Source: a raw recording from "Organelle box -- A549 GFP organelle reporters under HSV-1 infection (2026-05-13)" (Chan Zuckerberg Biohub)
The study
Live A549 human lung adenocarcinoma cells, each well carrying one GFP-tagged organelle marker, were left uninfected or infected with mCherry-tagged herpes simplex virus 1 (HSV-1) at MOI 3 and imaged on a spinning-disk confocal. The collection lets organelles be compared with and without infection.

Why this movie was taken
It is one of 8 uninfected control fields for the MAP4 marker; 16 infected fields come from well C2. Top left: GFP-MAP4 (microtubules), maximum projection that may not span the cells' whole depth. Top right: label-free phase, one plane. Bottom left: the virus's mCherry channel, one plane; no virus was added to this well. Bottom right: Hoechst (DNA), one plane. There are 8 frames, at 0, 3, 6, 9, 12, 15, 18 and 21 h after virus was added to the infected wells; 0.352 µm per pixel. Cells can move, divide or detach unseen between frames. Fluorescence is shown with gamma 0.7 and fixed contrast, and the brightest parts can saturate. Bleaching, drift and focus are uncorrected. Fields of one well may overlap and are not independent replicates. The field was not chosen for what it shows and may be uneventful.

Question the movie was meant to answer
Without virus, do the microtubule marker, cell shape, cell number and nuclei change over 21 h, and if so, how?

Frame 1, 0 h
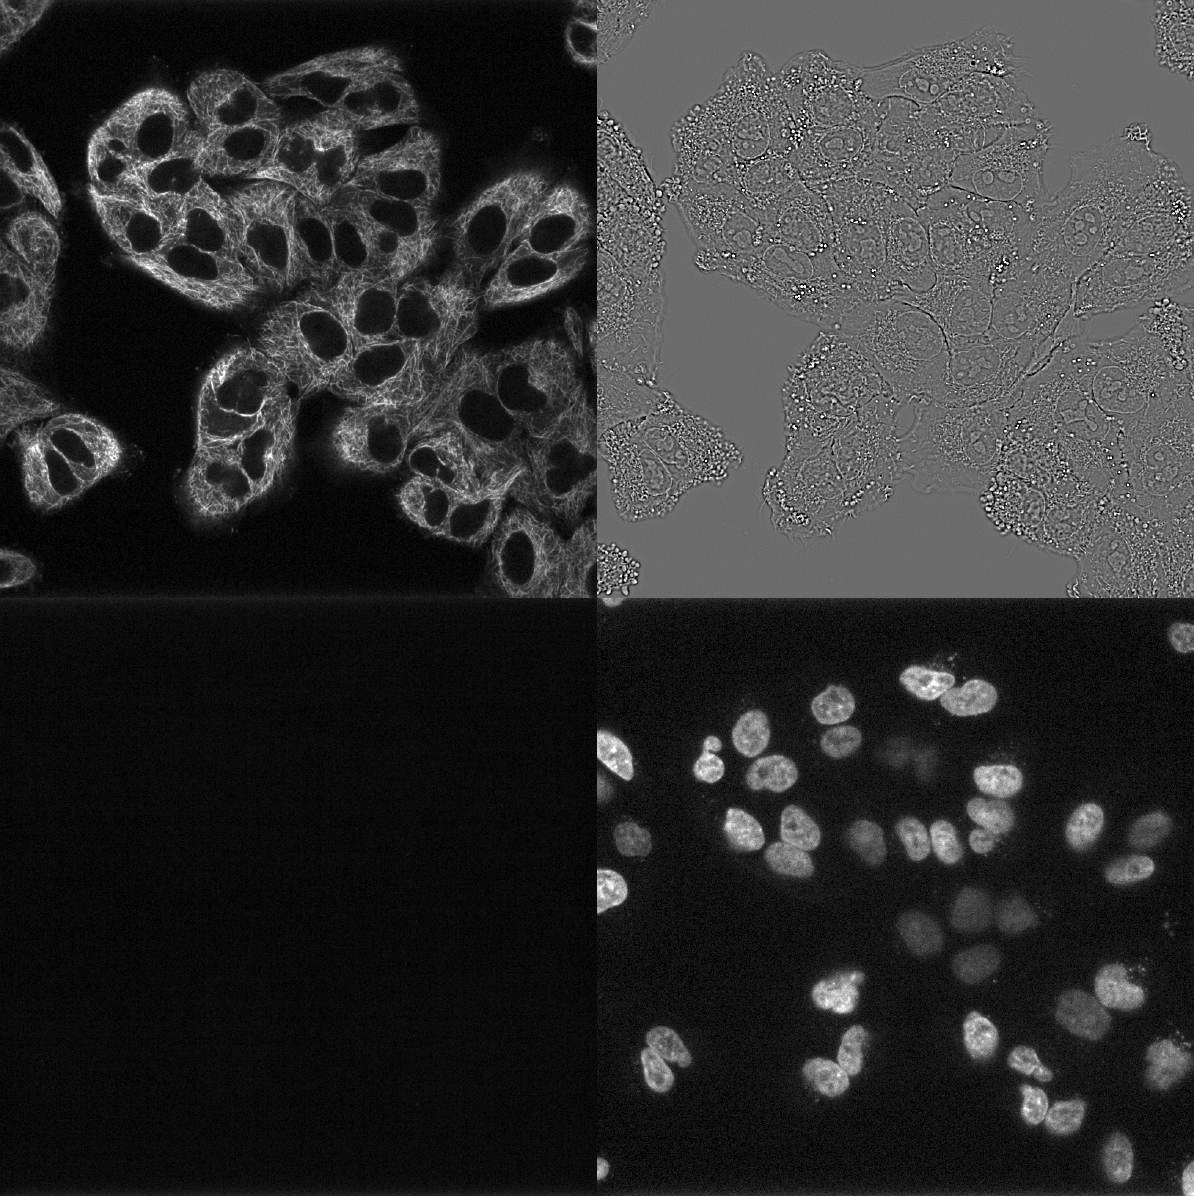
These A549 cells, an epithelial line from a lung adenocarcinoma, are growing as cohesive islands with bare substrate between them, so they still have room to spread and divide. GFP-MAP4 binds along the microtubule lattice and, in other work, stabilises it; it therefore reports where polymer lies, although the tagged protein may itself make microtubules somewhat more stable. Microtubules turn over constantly, carry organelles, help shape the cell, and are rebuilt into a spindle at mitosis. HSV-1 uses them to bring capsids to the nucleus, so this uninfected well shows how much they change through growth, movement and imaging alone.

At 0 h the population looks to be in interphase: MAP4 marks dense filament meshes that surround dark, MAP4-excluded nuclei and run along the curved outer margins of the islands, and I see no clear spindle or condensed chromosomes. Several nuclei are lobed or have a small DNA body beside them, probably reflecting the unstable genome of this tumour line. In one island, a thick microtubule bundle curves against an irregular nucleus. The dimmer Hoechst of a central group could mean less dye or nuclei outside the single plane, rather than less DNA. Refractile granules crowd many cell edges, perhaps lipid droplets or lamellar-body-like vesicles. The mCherry channel is blank, as expected.

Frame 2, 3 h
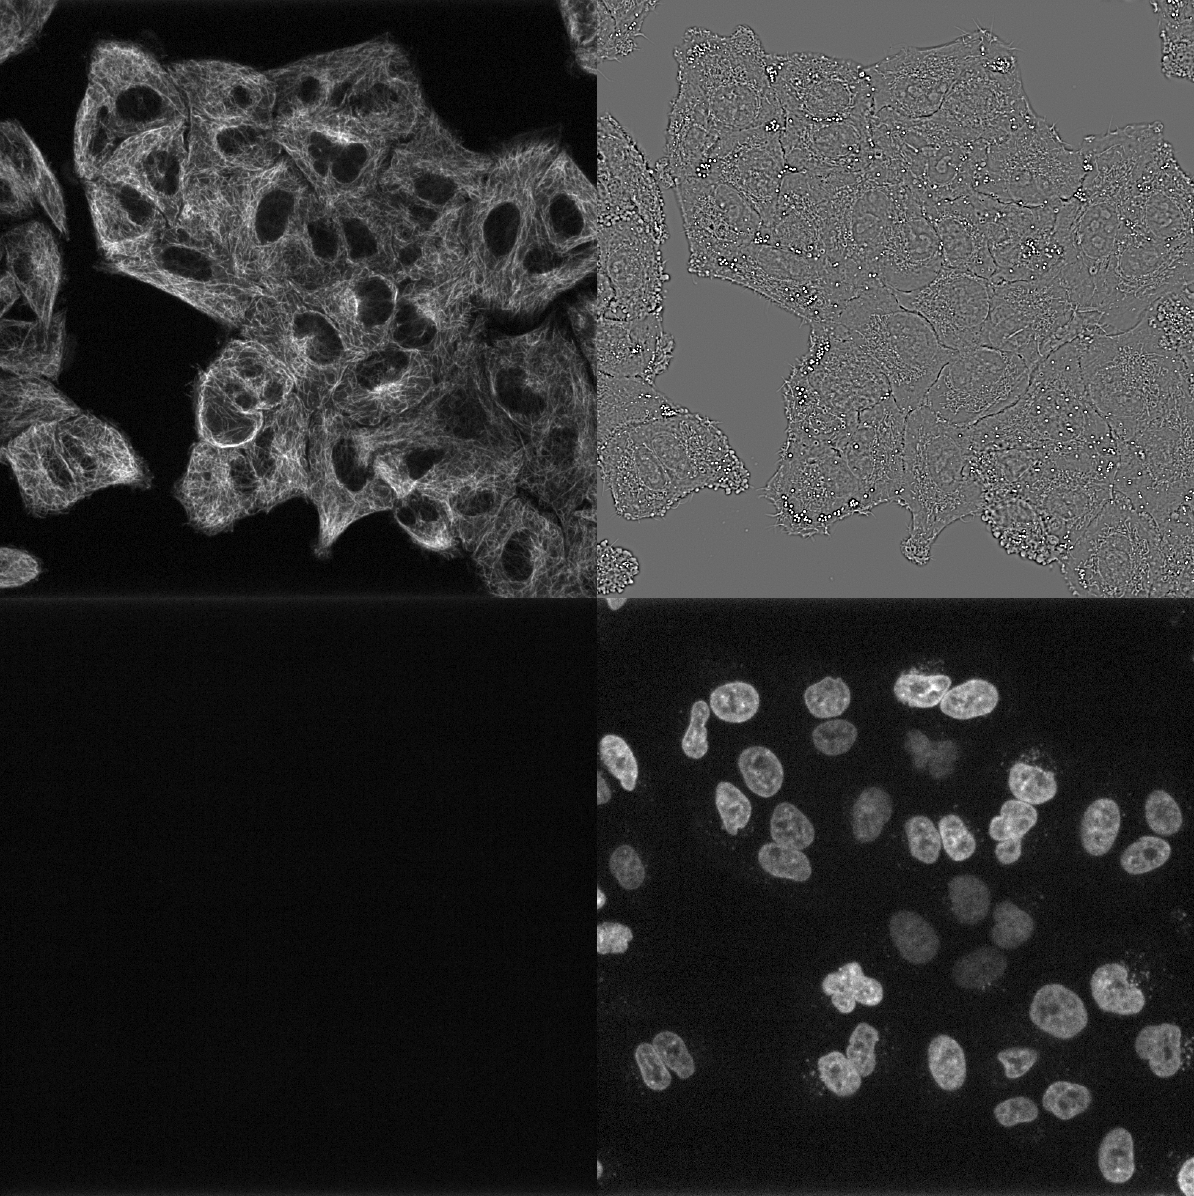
The islands are spreading and flattening, closing gaps between neighbours without any visible division; cells now cover about 77% of the field, against 70% at 0 h. Their rounded margins have become straight or concave arcs between protruding corners, as expected when actomyosin tension pulls between adhesions, and a cell at the lower edge has extended a tapering process filled with MAP4-marked microtubules. Recovery from handling or a medium change before imaging could explain this early spreading.

The MAP4 mesh is now more open, with filaments resolved across wider cells. The nuclear voids look smaller and less dark, probably because microtubules lie over or under the nuclei, though a shift in the projected depth could contribute. Many nuclei look broader and sharper, fitting flattening or better focus.

The irregular nucleus now has distinct lobes, with MAP4 in the clefts. The thick bundle beside it has become a ring, but this mostly encloses a DNA-free, granular part of the cytoplasm that the bundle already bordered at 0 h, so nothing shows the ring squeezing the nucleus. One apparent small DNA body noted at 0 h now looks continuous with its nucleus, so it was probably a lobe. The mCherry channel remains blank.

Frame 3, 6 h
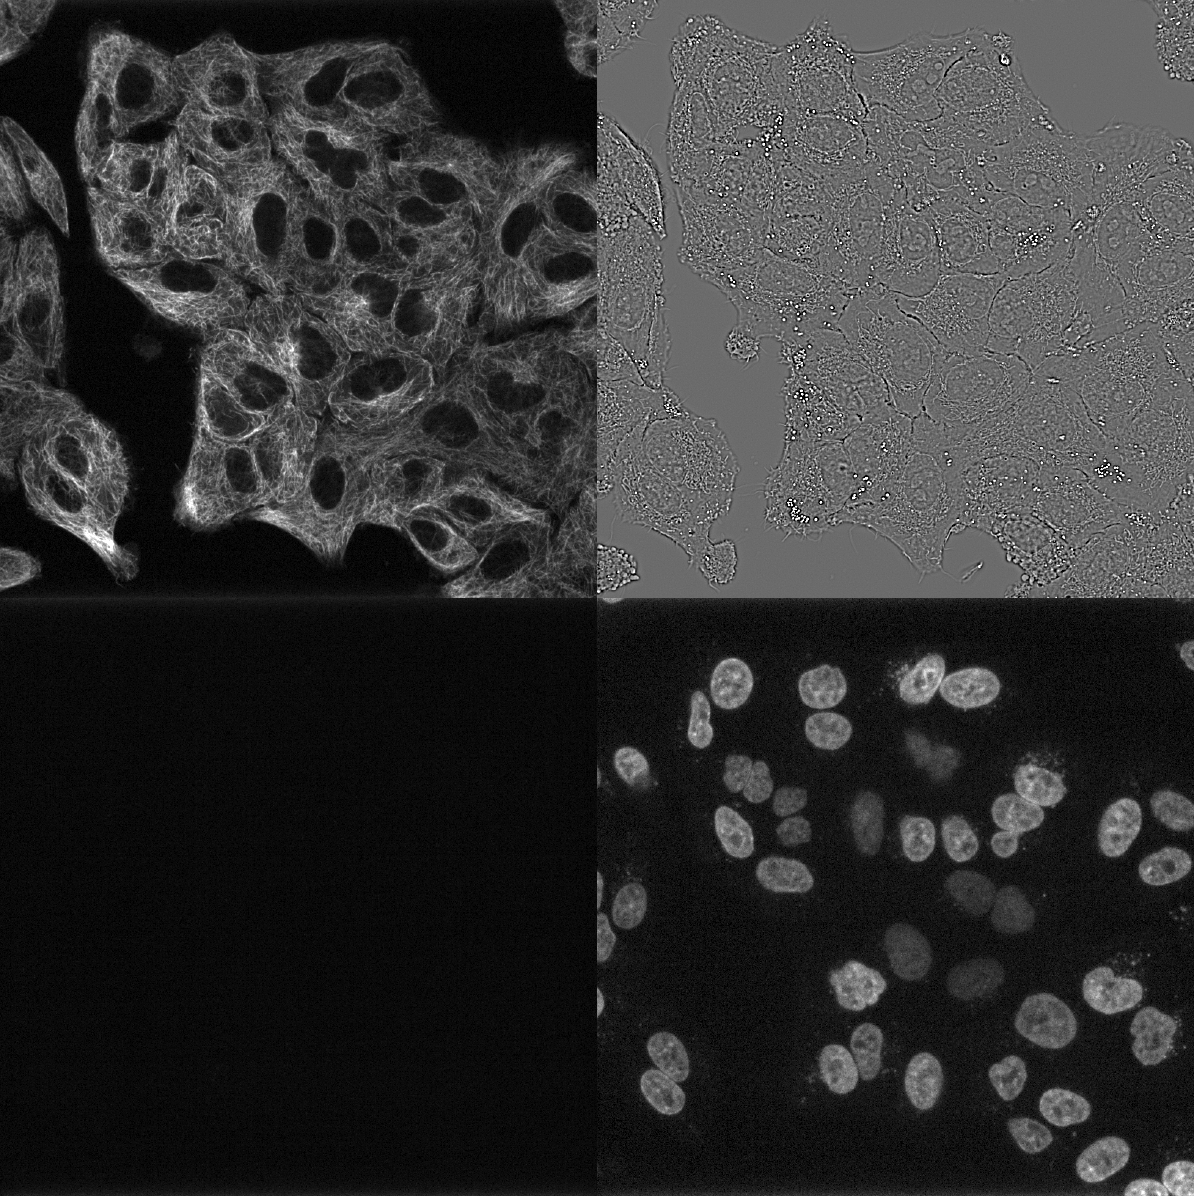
Two cells have probably divided within the main island since 3 h. Near its outer flank, two interphase nuclei have been replaced by about four small, dimmer DNA bodies, two closely apposed. MAP4 there marks compact cells with curled microtubules, as expected of daughters rebuilding interphase arrays. No spindle was caught, and the lobed DNA could also reflect faulty segregation or nuclear fragmentation.

Elsewhere the cells keep remodelling their edges. The tapering process has broadened into a triangular protrusion, while a cell across the gap has drawn out a tail packed with microtubules, perhaps for migration or left by retraction. A granular knob with faint MAP4 and no visible DNA now hangs from the island's edge, possibly a bleb or retracting process.

The irregular nucleus has become compact and scalloped, while the MAP4 bundle still borders the DNA-free area beside it, so its change of shape does not follow loss of the bundle. Nuclear voids are slightly darker than at 3 h but still paler than at 0 h, so flattening of the cells and a depth shift both remain possible. mCherry remains blank.

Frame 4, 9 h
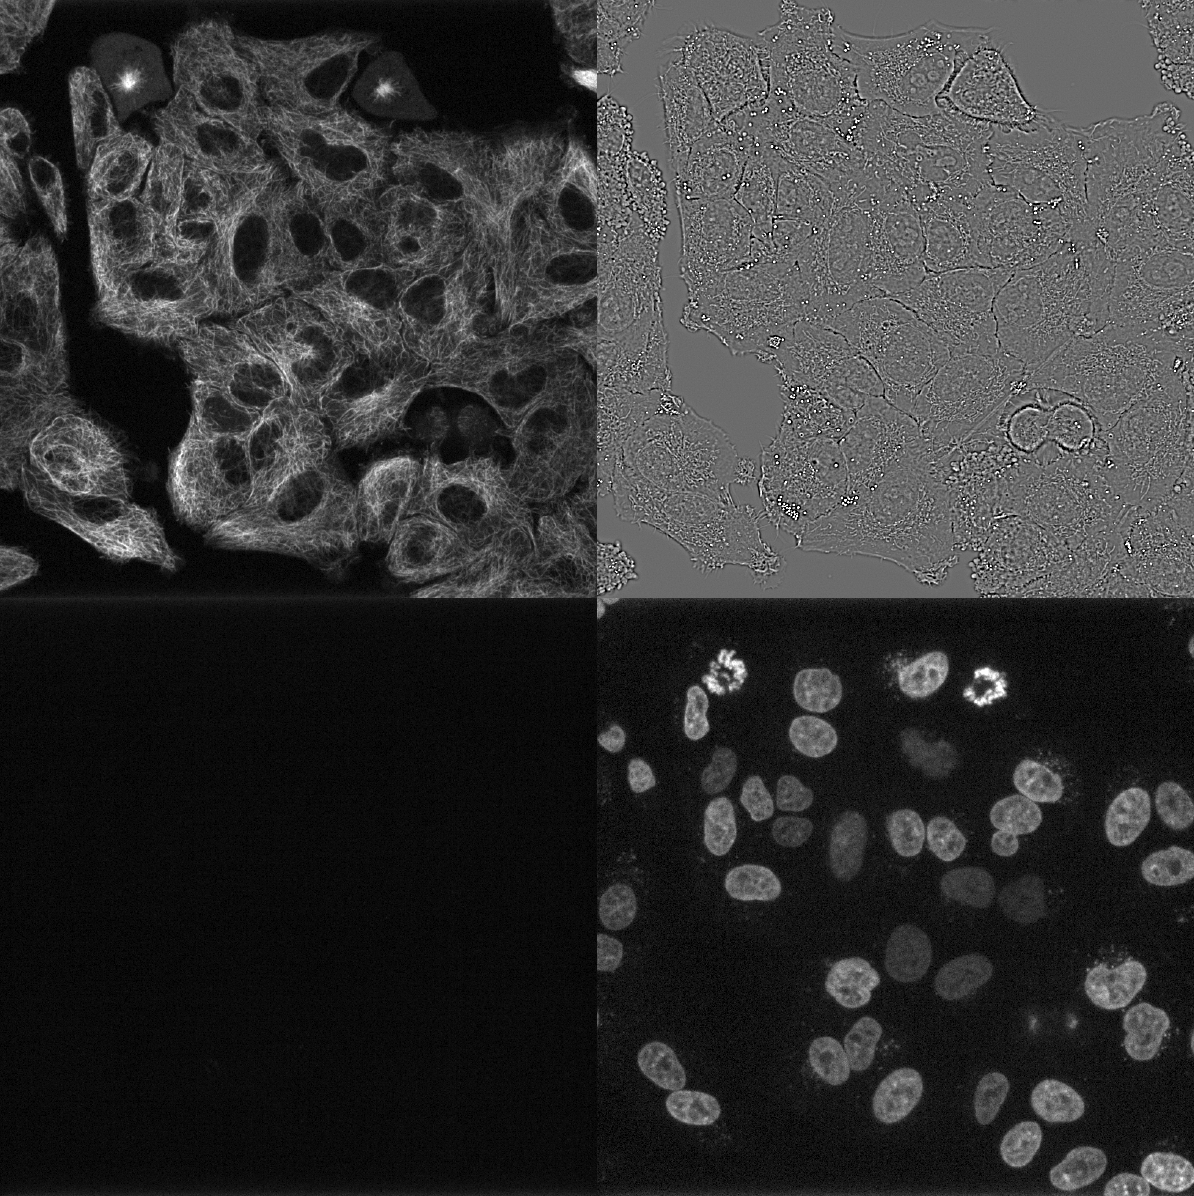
Two cells at the outer edge of the main island have entered mitosis, and a third, inside it, is finishing division. In the edge pair, the interphase mesh is gone: MAP4 is diffuse in the cytoplasm except for one intense focus at the centre of a ring of condensed chromosomes. This fits prometaphase, probably with the spindle viewed along its axis, though a monopolar spindle is possible. In other cells, Cdk1 phosphorylation weakens MAP4 binding as microtubules turn over faster, which would explain the diffuse pool.

The third cell had a large nucleus at 6 h; it is now rounded and cleaved into two lobes, each with a small DNA mass, as in late anaphase or telophase. Its dim MAP4 and DNA probably reflect height above the imaged planes. Neighbours' microtubules curve around it.

The four small DNA bodies from 6 h are now separate, smoother nuclei, favouring two earlier divisions over fragmentation. The granular knob is gone, and the triangular protrusion has merged into a broader edge. mCherry stays blank.

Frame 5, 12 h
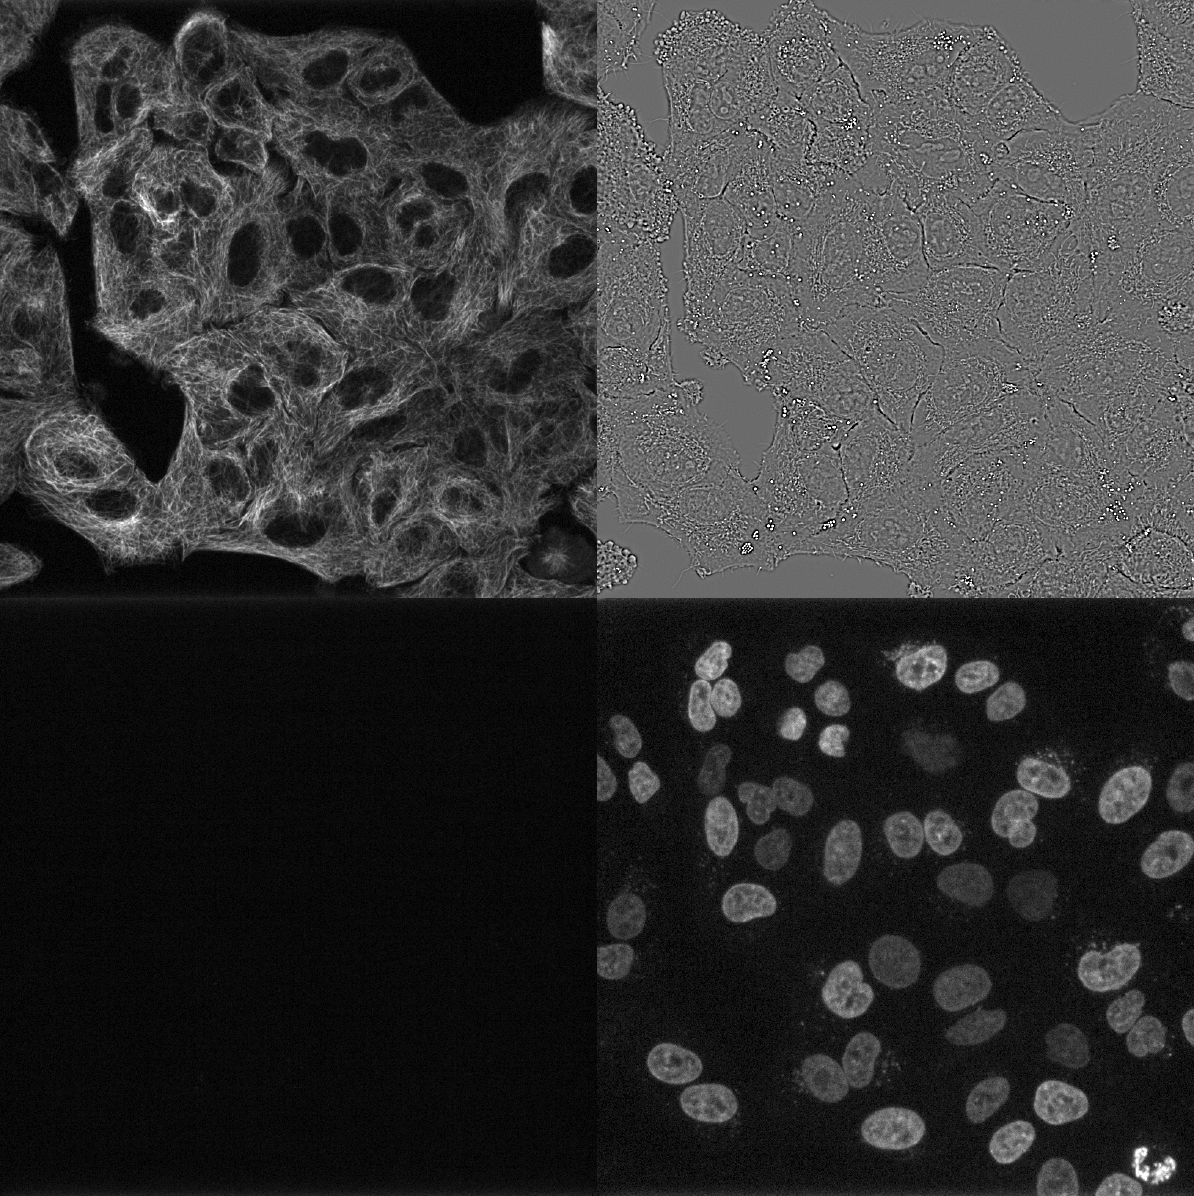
Both edge cells in prometaphase at 9 h have finished mitosis: each chromosome ring has been replaced by a pair of small nuclei, and MAP4 again marks interphase filaments. Two-way division makes lasting monopolar arrest unlikely and favours a spindle seen end-on. The cleaving cell's daughters now probably have separated, dim nuclei and have flattened into the space it occupied, so neighbours' microtubules no longer skirt a rounded body.

At the upper edge, four compact nuclei replace two larger ones, suggesting two more divisions completed unseen within 3 h. A lobed nucleus on the opposite flank has probably divided too. Another cell has entered prometaphase, with a horseshoe of condensed chromosomes around a small MAP4 aster in diffuse cytoplasmic signal.

The separate cell group has joined the main island, where MAP4 bundles follow a concave edge, probably under actomyosin tension. One of the small nuclei first seen at 6 h is now multilobed, so faulty segregation remains possible there. mCherry remains blank.

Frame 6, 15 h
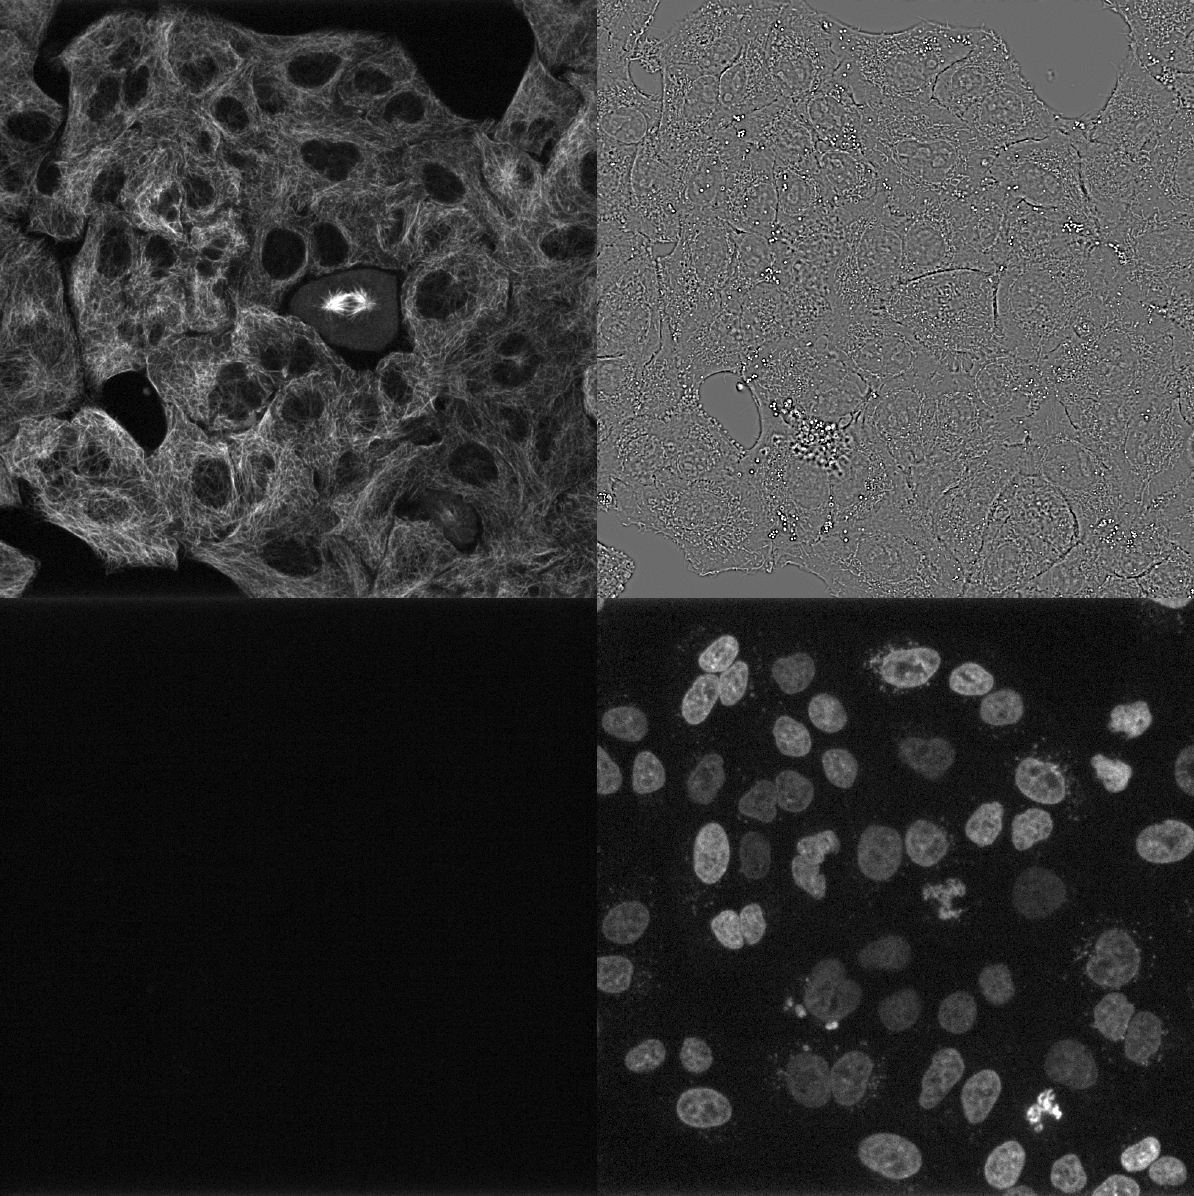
Division continues as the monolayer fills in. A central cell that was in interphase at 12 h is now in prometaphase: MAP4 marks a short bipolar spindle seen from the side, amid diffuse cytoplasmic signal. Its condensed chromosomes are still irregularly spread, so the metaphase plate has probably not formed. A second cell, near the lower margin, also has condensed chromosomes, with only a weak MAP4 focus. The central cell's chromosomes are sharply resolved yet far dimmer than the second cell's, and its nucleus was dim before, so this cell probably holds less Hoechst.

The 12 h prometaphase cell has become a pair of nuclei. At least four other interphase nuclei have been replaced by pairs, including lumpy, bright daughters by the upper gap, whose chromatin is probably still decondensing. The nucleus multilobed at 12 h is now smoother, weakening my case for faulty segregation.

Neighbouring cells have closed most of the channel, leaving an oval hole edged by MAP4 bundles. Beside it, a refractile cluster with small, bright DNA fragments suggests apoptotic debris. The irregular nucleus next to it persists in a MAP4-filled cell with its notch, but is broader and has lost about half its in-plane Hoechst signal. It may have flattened or left the plane while the debris came from another cell, though fragments shed by this nucleus cannot be excluded. mCherry remains blank.

